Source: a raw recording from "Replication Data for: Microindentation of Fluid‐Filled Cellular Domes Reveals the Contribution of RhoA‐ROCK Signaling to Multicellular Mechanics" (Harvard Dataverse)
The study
The authors indent fluid-filled domes, where a cultured cell monolayer lifts off the dish, with a micro-tensiometer to probe RhoA-ROCK control of multicellular mechanics. Cell type and species are not stated; a lab sheet suggests iPSC-derived choroid-plexus-like epithelium (inferred).

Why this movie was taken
It belongs to a permeability assay with 4 kDa dextran, in which nine fields were each recorded twice at '0hr' and twice at '2hr' of Rho activation (Rho Activator II, inferred; dose unknown), with no untreated time-matched control. This is the last recording of field 4, begun 183 min after the first baseline began, with higher detector gain and, in some fields, changed focus. Live top view, one panel, one confocal plane. Grey is 488 nm-excited fluorescence, inferred to be dextran; darker areas then hold less dye in the optical section. Cells are not known to be labelled, domes are not annotated, and the bright specks are unidentified. 15 frames, 86 s apart, over 1198 s (20.0 min); 3.04 µm/pixel, field 3.1 mm wide, binned 2x2. Contrast is fixed within the movie, with the brightest specks clipped; brightness cannot be compared between movies. Dextran and drug addition times are unrecorded; no stimulus is recorded during filming.

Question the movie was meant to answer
Does the dextran signal in and around the monolayer change over 20 min at nominal 2 h of Rho activation, and if so, where?

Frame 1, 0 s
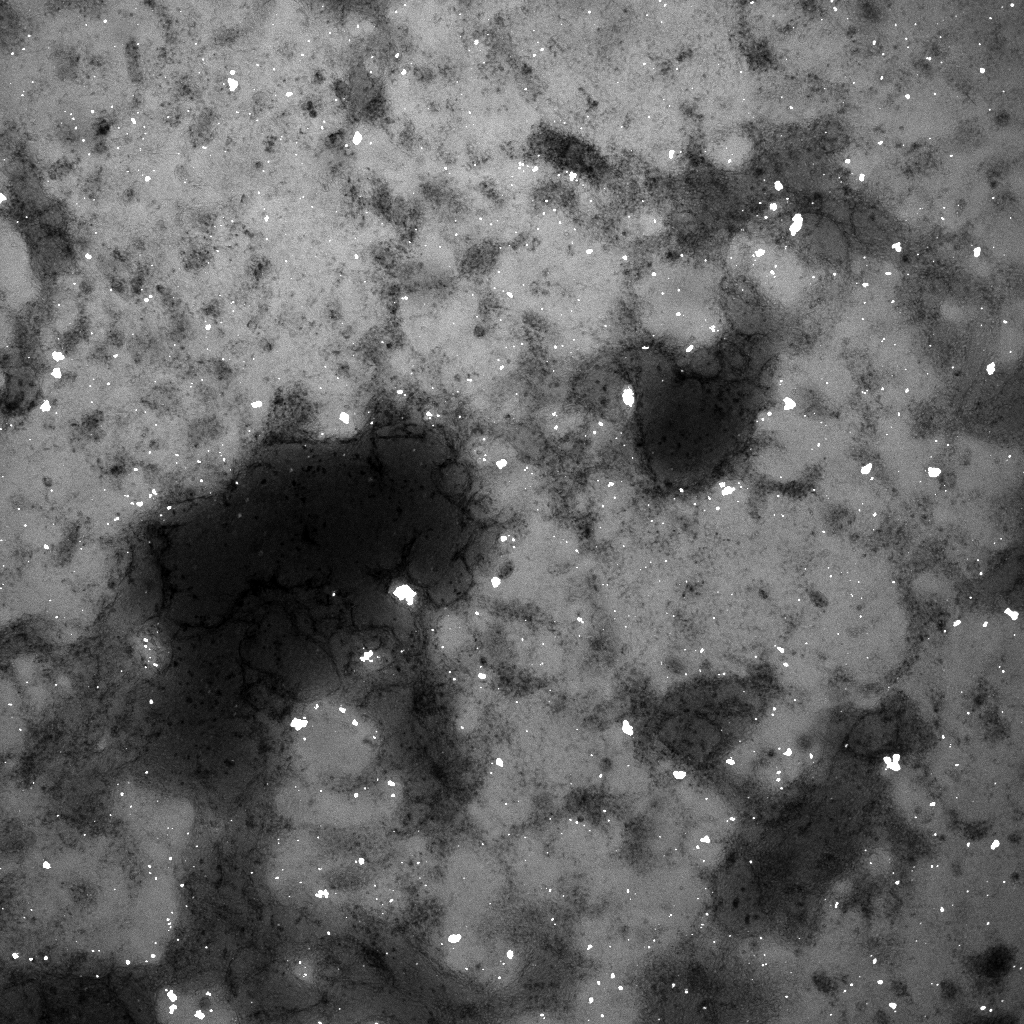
This is a cultured epithelial monolayer, probably choroid-plexus-like, whose cells seal to one another and separate the medium above from the fluid beneath. In other dome-forming epithelia, pumping moves fluid across the sheet, and the trapped fluid lifts it off the dish [PMC10690596]. Dextran of 4 kDa crosses intact membranes poorly, so over minutes it should pass mainly between cells, through leaky junctions or breaks. RhoA-ROCK drives actomyosin contraction, which can tense junctions and loosen that seal [PMC7278945]; the recording asks whether dye shifts between compartments at nominally 2 h of Rho activation.

At the start, dextran is already unevenly distributed. Most of the field holds plentiful dye, while a region about 1 mm across and a smaller one about 0.4 mm across give only about 13% and 24% of the signal of the dye-rich areas. In both, the dye signal falls gradually from the margin to the centre, which would fit dye-poor fluid under raised, sloping domes, but thick or folded tissue crossing the confocal plane could look the same. Dark branching lines along the edges, and in places across the interior, are probably folds or cell bodies excluding dye; small dark dots inside probably mark single cells, as the mottling elsewhere does. Intermediate grey areas could be partly filled compartments or sheet at another height. One frame cannot show whether dye is entering, leaving or at steady state.

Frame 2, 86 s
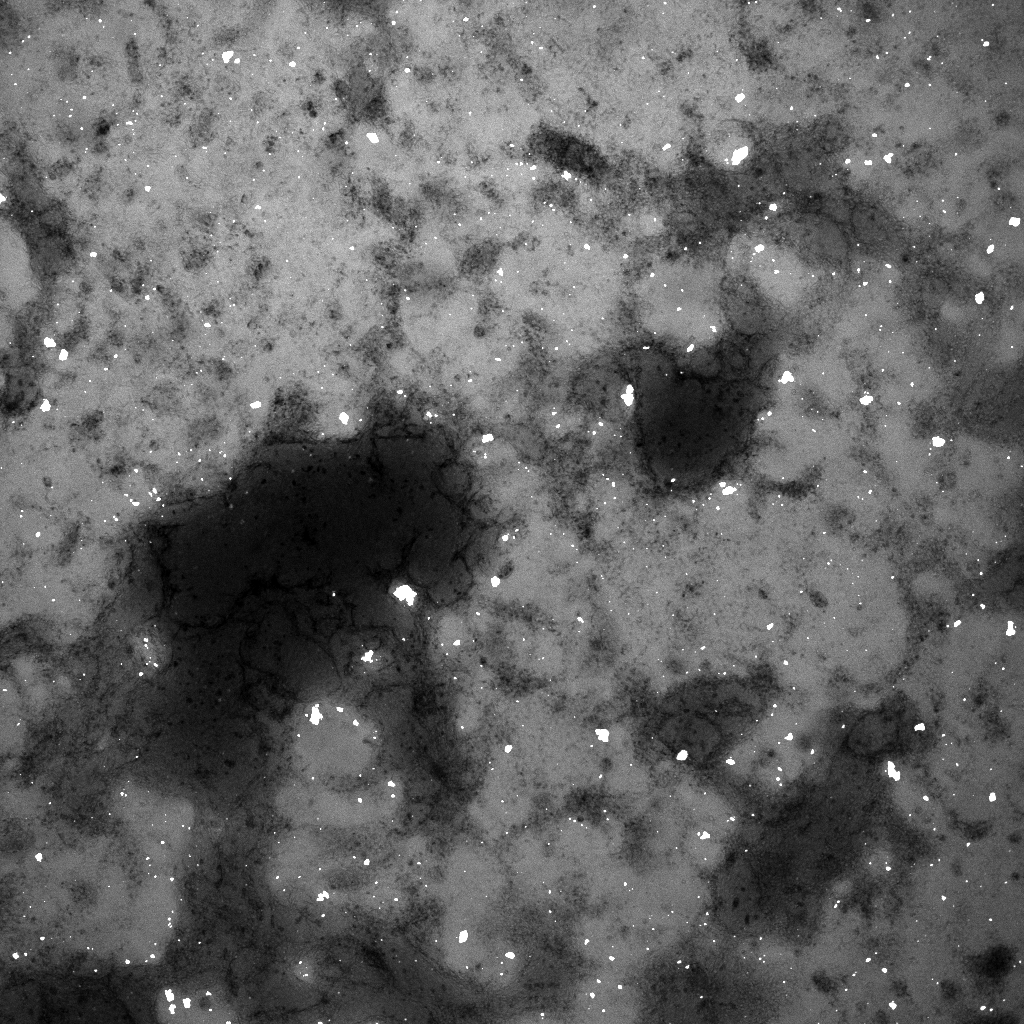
The sheet keeps its dye compartments separate over these 86 s, with no visible filling of the dye-poor regions or retreat of their margins. That stability is informative: a 4 kDa dextran diffusing freely in water should spread roughly 150 µm in this time, enough to blur an open boundary. The margins stay sharp, so the two regions are probably closed off by cells or filled with tissue that excludes dye, rather than open to the surrounding dye. A slow leak through junctions remains possible, since one interval is too short to reveal it.

The branching folds and mottled cells also hold their positions, so the monolayer shows no visible contraction or dome collapse. Many of the unidentified bright particles shift by tens of micrometres or more while others stay fixed, including one beside the smaller region. The mobile ones are probably loose in fluid and the fixed ones stuck to cells; their movement is not evidence of dextran crossing the sheet.

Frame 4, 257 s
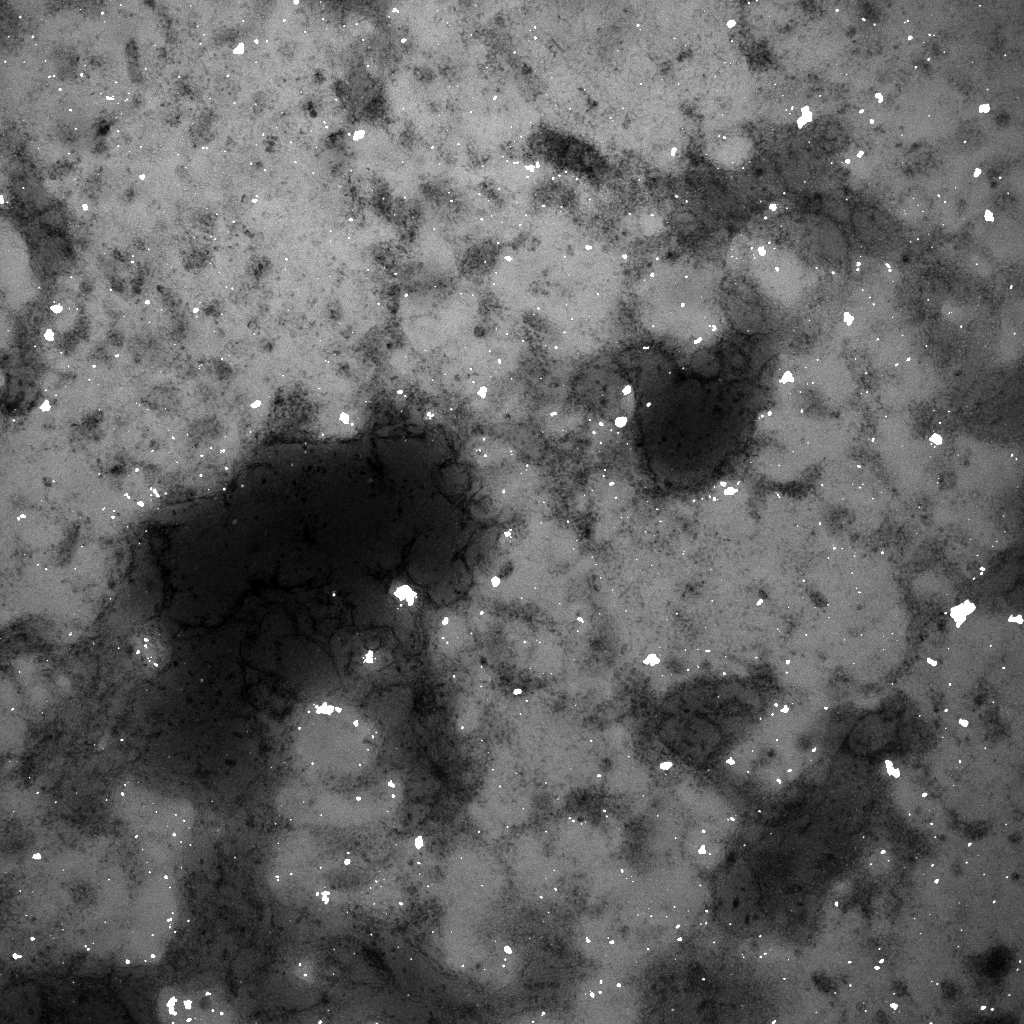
The monolayer still holds its dye-poor compartments against the surrounding dextran, and 257 s is a harder test than the first interval. By now freely diffusing 4 kDa dextran would have spread about 260 µm, more than the radius of the smaller region, yet its dye signal is unchanged and the folds at its edge stay in place. Open contact with the dye-rich fluid is therefore unlikely, leaving a cell seal or dye-excluding tissue; a slow junctional leak remains possible.

The fluid in the dye-rich space is probably flowing gently. Some particles travel 100 to 300 µm, too far for objects this size to diffuse, while the cell layer stays put. One leaves a small, round, dye-rich pocket that it had partly covered, and a large clump appears near the field's edge. A clump lying against the smaller region splits: one part stays, while the other slides roughly 80 to 90 µm along the margin, so it was only loosely held. RhoA-driven contraction is not visible here.

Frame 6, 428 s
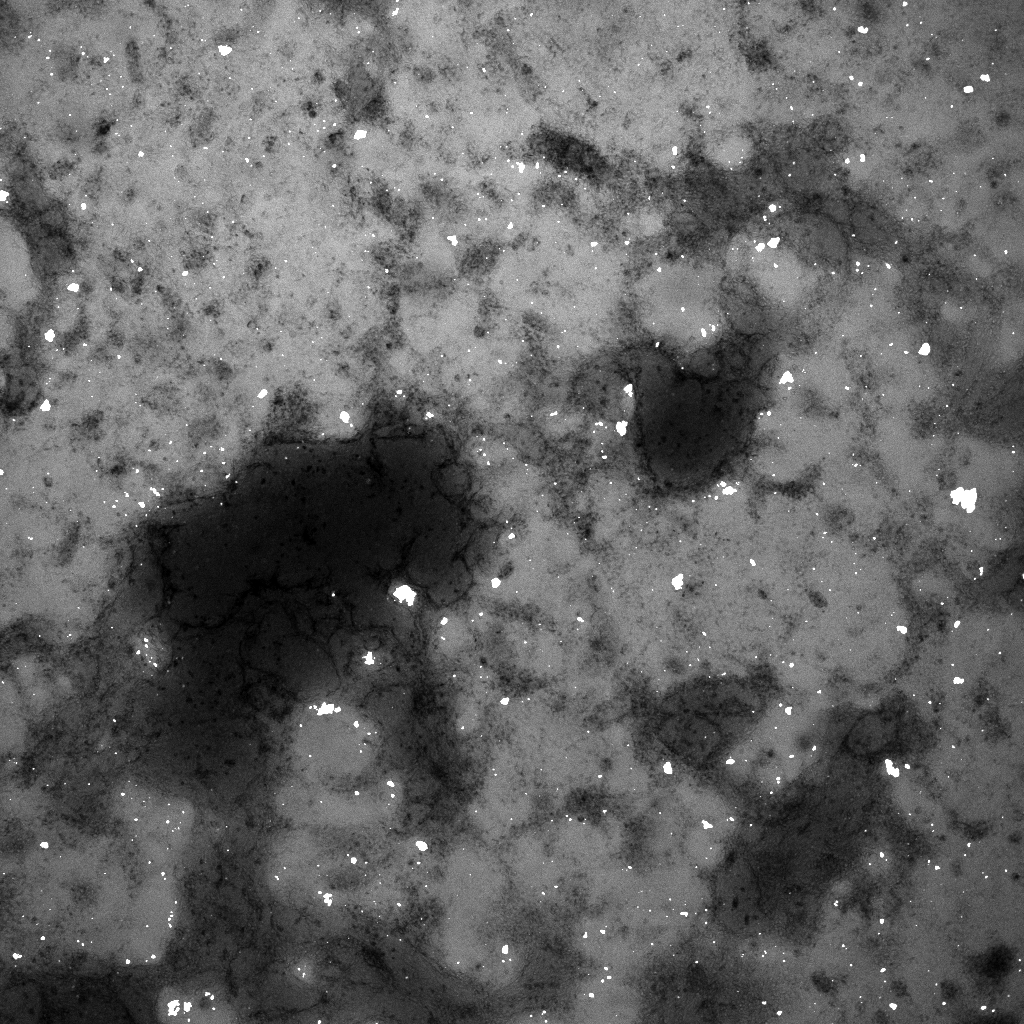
The sheet still keeps most dextran out of both dye-poor regions, and this interval extends that test to the larger one. Over 428 s, freely diffusing 4 kDa dextran should spread about 335 µm, more than the roughly 270 µm half-width of the larger region's dark core, yet neither interior visibly brightens and the bordering folds stay put. Relative to the dye-rich fluid, both interiors gain only about 0.3 to 0.4 percentage points in this interval, which could be the start of a slow leak or a slight change in how light reaches the section. An open connection would do far more, unless these are thick tissue with little fluid to fill.

The surrounding fluid keeps flowing, and its motion now looks directional: several loose clumps in the centre and on the smaller region's side of the field move the same way over successive intervals, mostly 50 to 220 µm per 86 s, one of them into a round dye-rich pocket. Shared drift fits bulk flow, perhaps thermal convection. Clumps at the regions' edges hardly move, probably because they stick to cells. The unmoving folds give no sign of contraction or dome collapse.

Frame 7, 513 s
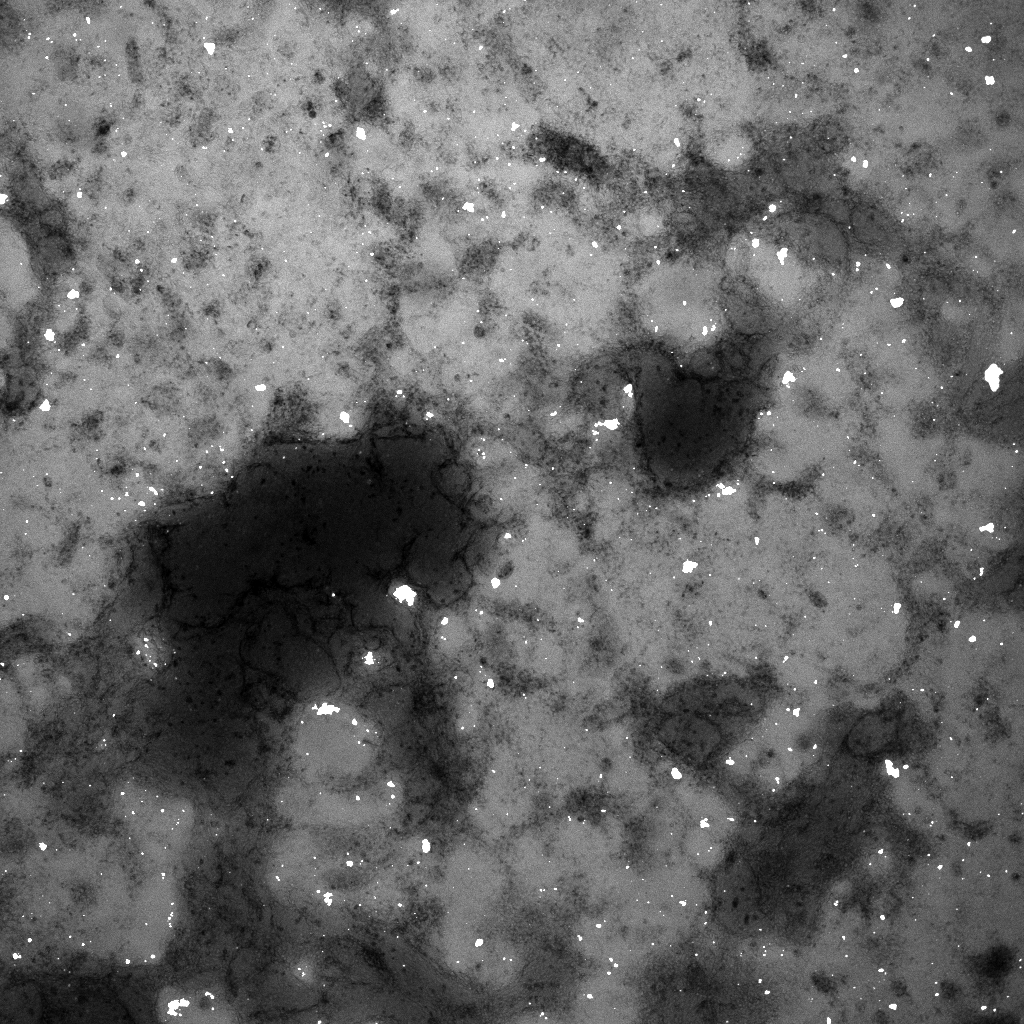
The sheet still shuts most dextran out of both dye-poor regions, and the bordering folds stay put, so there is no sign of a fast leak, contraction or dome collapse. A slow, slight brightening continues, however: the larger core now gives about 13.8% and the smaller region about 25.2% of the signal of the dye-rich fluid, each 0.3 points more than 86 s before. This is too little to see by eye, and a slow leak or stray light from above or below the section could cause it.

The dye-rich fluid keeps moving, and what looks like the same large clump travels about 380 µm in 86 s, tumbling as it goes, across ground mottled with cells. It therefore probably lies in open medium over the sheet, not in a small closed pocket. Such stirring should replenish dextran outside the dye-poor regions, so local depletion is unlikely to explain why they stay dark. A tight seal, or dye-excluding tissue, explains it better.

The flow is not uniform: another clump moves about 160 µm on a diverging path, and one in a round pocket shifts the opposite way. That fits recirculation, or clumps riding at different heights. A clump beside the smaller region stretches and shifts about 40 µm, so it is probably only loosely held.

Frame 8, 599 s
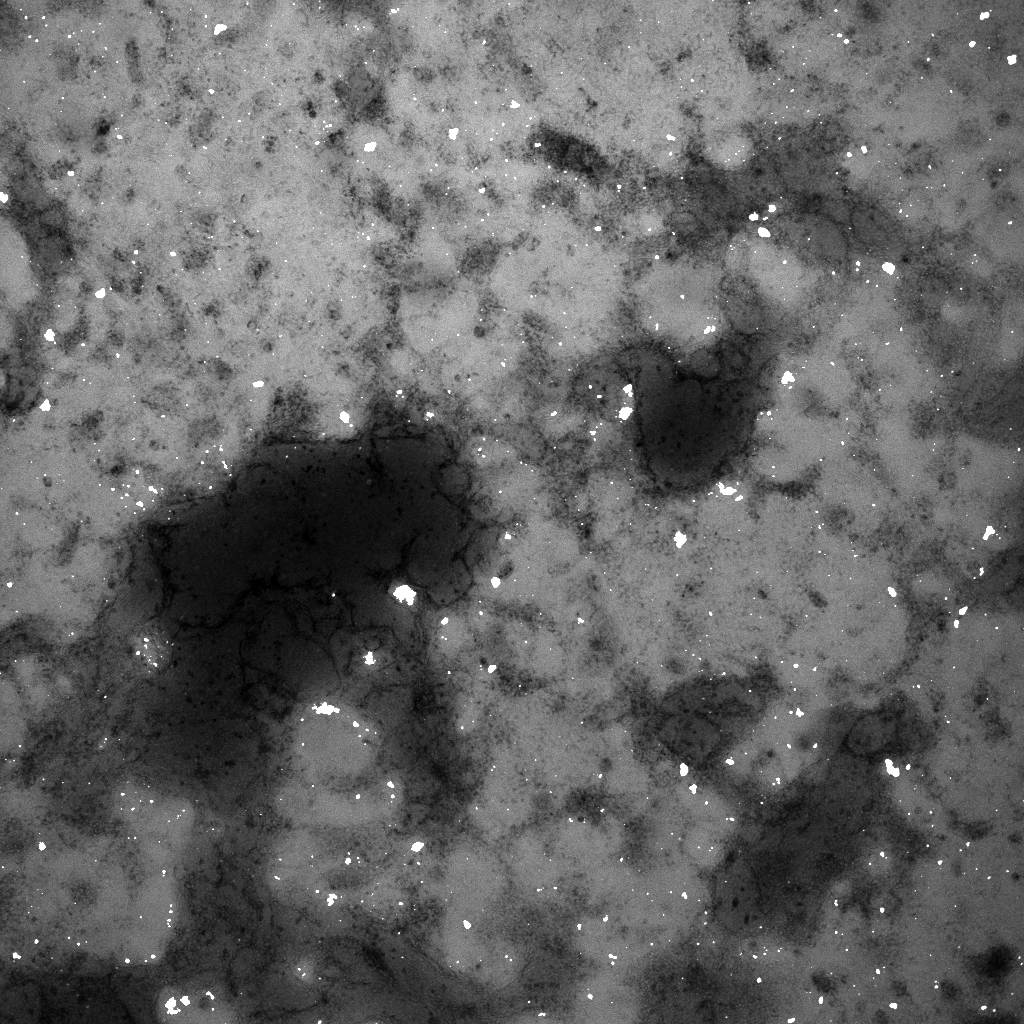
The sheet still separates its dye compartments at about 10 min: neither dye-poor region visibly brightens, and the folds around them stay in place. Freely diffusing 4 kDa dextran could have spread about 395 µm by now, so a tight seal or dye-excluding tissue remains the best explanation for most of the exclusion. The slight rise is almost flat over this interval: both interiors stand within about a tenth of a percentage point of their level 86 s ago, and 0.7 to 1.0 points above the start. The tissue shows no visible contraction or dome collapse.

The overlying fluid probably now carries its clumps more coherently. Four of them, in the centre and around the smaller region, drift roughly the same way by 80 to 110 µm. Two of these leave a round dye-rich pocket together. One had drifted in by 428 s; the other had lain near the pocket's edge since the start, so it has probably just broken loose. The pocket is therefore open to the medium, and the opposite motion noted at 513 s was temporary. The large clump has disappeared, probably swept out of the field or the focal plane.

The loosely held clump beside the smaller region moves about 60 µm to its margin and gathers next to another there, without entering the dye-poor interior. Cell folds may catch such debris.

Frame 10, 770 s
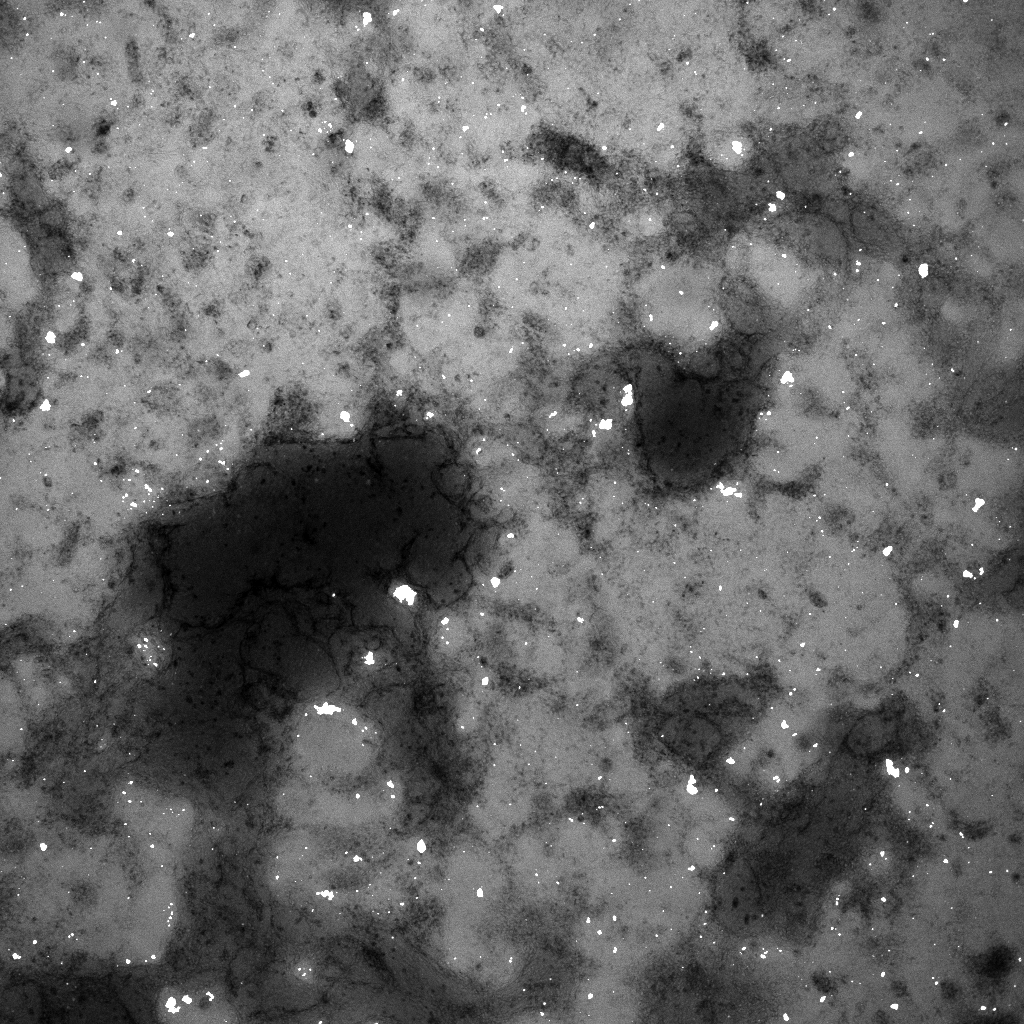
The sheet still holds most dextran out of both dye-poor regions at nearly 13 min, although freely diffusing dye could have spread about 450 µm by now, and the folds keep their positions, so contraction or dome collapse remains undetected. The slow rise resumes: the interiors reach about 14.3% and 25.7% of the signal of the dye-rich fluid, 0.4 to 0.5 points up in 171 s and still hard to see by eye. That would fit a slow leak, but also stray light in a thick optical section.

The overlying fluid still brings new medium to the smaller region's margin. A loose clump approaches at about 200 µm per 86 s, touches the cell folds and comes to lie about 50 µm off the region's flank at 770 s. Its path bends only slightly, so it is weak evidence that a raised dome diverts the flow. What is probably another clump travels about 250 µm into a small, round, dye-rich pocket, then almost stops there, perhaps caught on cells.

The coherent drift of the last interval has broken up: one clump, after pausing, moves about 100 µm on a diverging path. A large clump appears briefly at the field's edge and is gone again. It lies about 400 µm farther along the path of the one lost earlier, so it is probably the same clump carried onward, in and out of the section.

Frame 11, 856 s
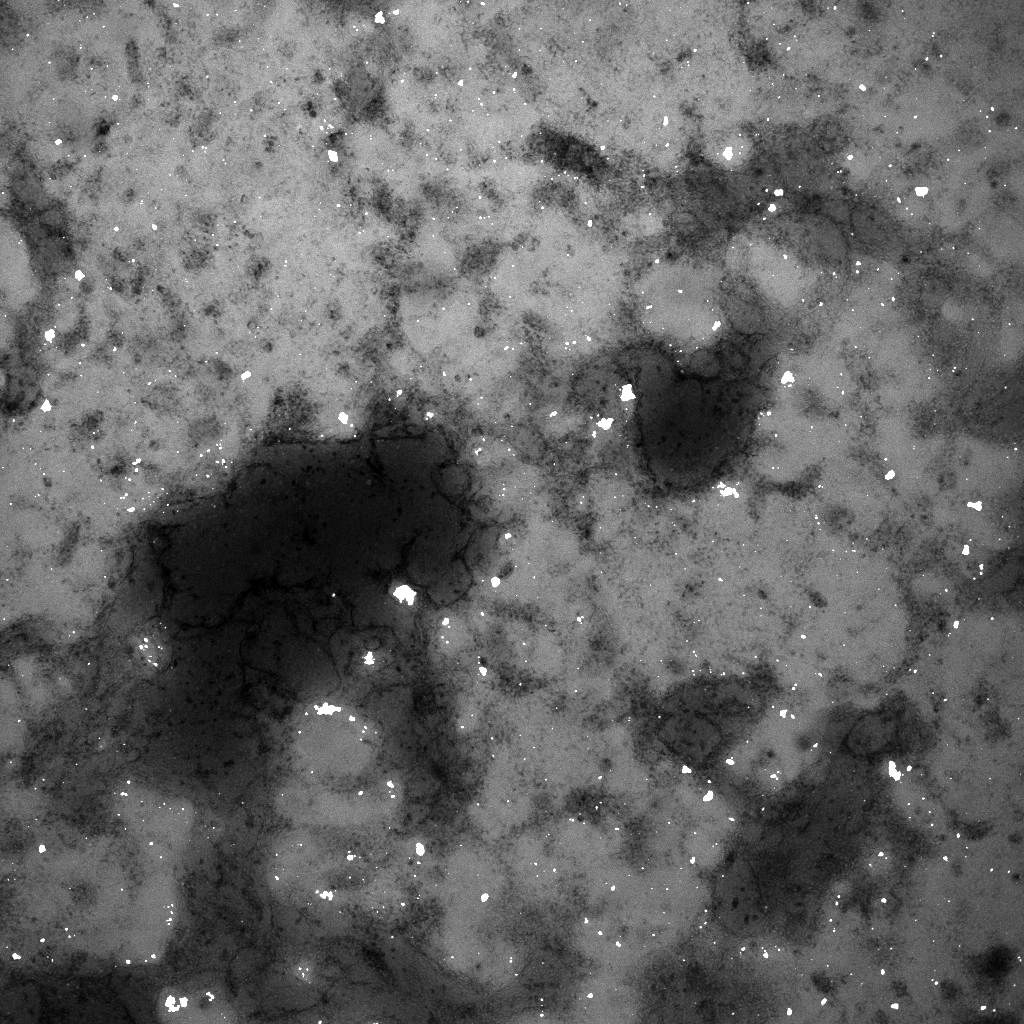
The sheet still holds its dye compartments apart at just over 14 min. Neither dye-poor region visibly brightens, their dye signal relative to the dye-rich fluid is unchanged over this interval, and the bordering folds keep their positions, so there is again no sign of a fast leak, contraction or dome collapse. A slow junctional leak, or tissue that simply excludes dye, remains possible.

The fluid over the open sheet beyond the smaller region is probably moving as one local stream: two clumps, if correctly matched between frames, travel in the same direction by about 230 to 240 µm, one nearly 0.9 mm ahead of the other. Nearby, another shifts only about 75 µm and one hardly moves, so flow or attachment differs over short distances. Against the smaller region, the clumps stay put, including the one that had just arrived on its flank, so that one has probably caught on the cells; another becomes more compact without leaving the margin, as if turning or folding while held there.

The clump that had almost stopped in the round, dye-rich pocket shifts only about 30 µm and remains inside its outline, supporting the idea that it is loosely caught.

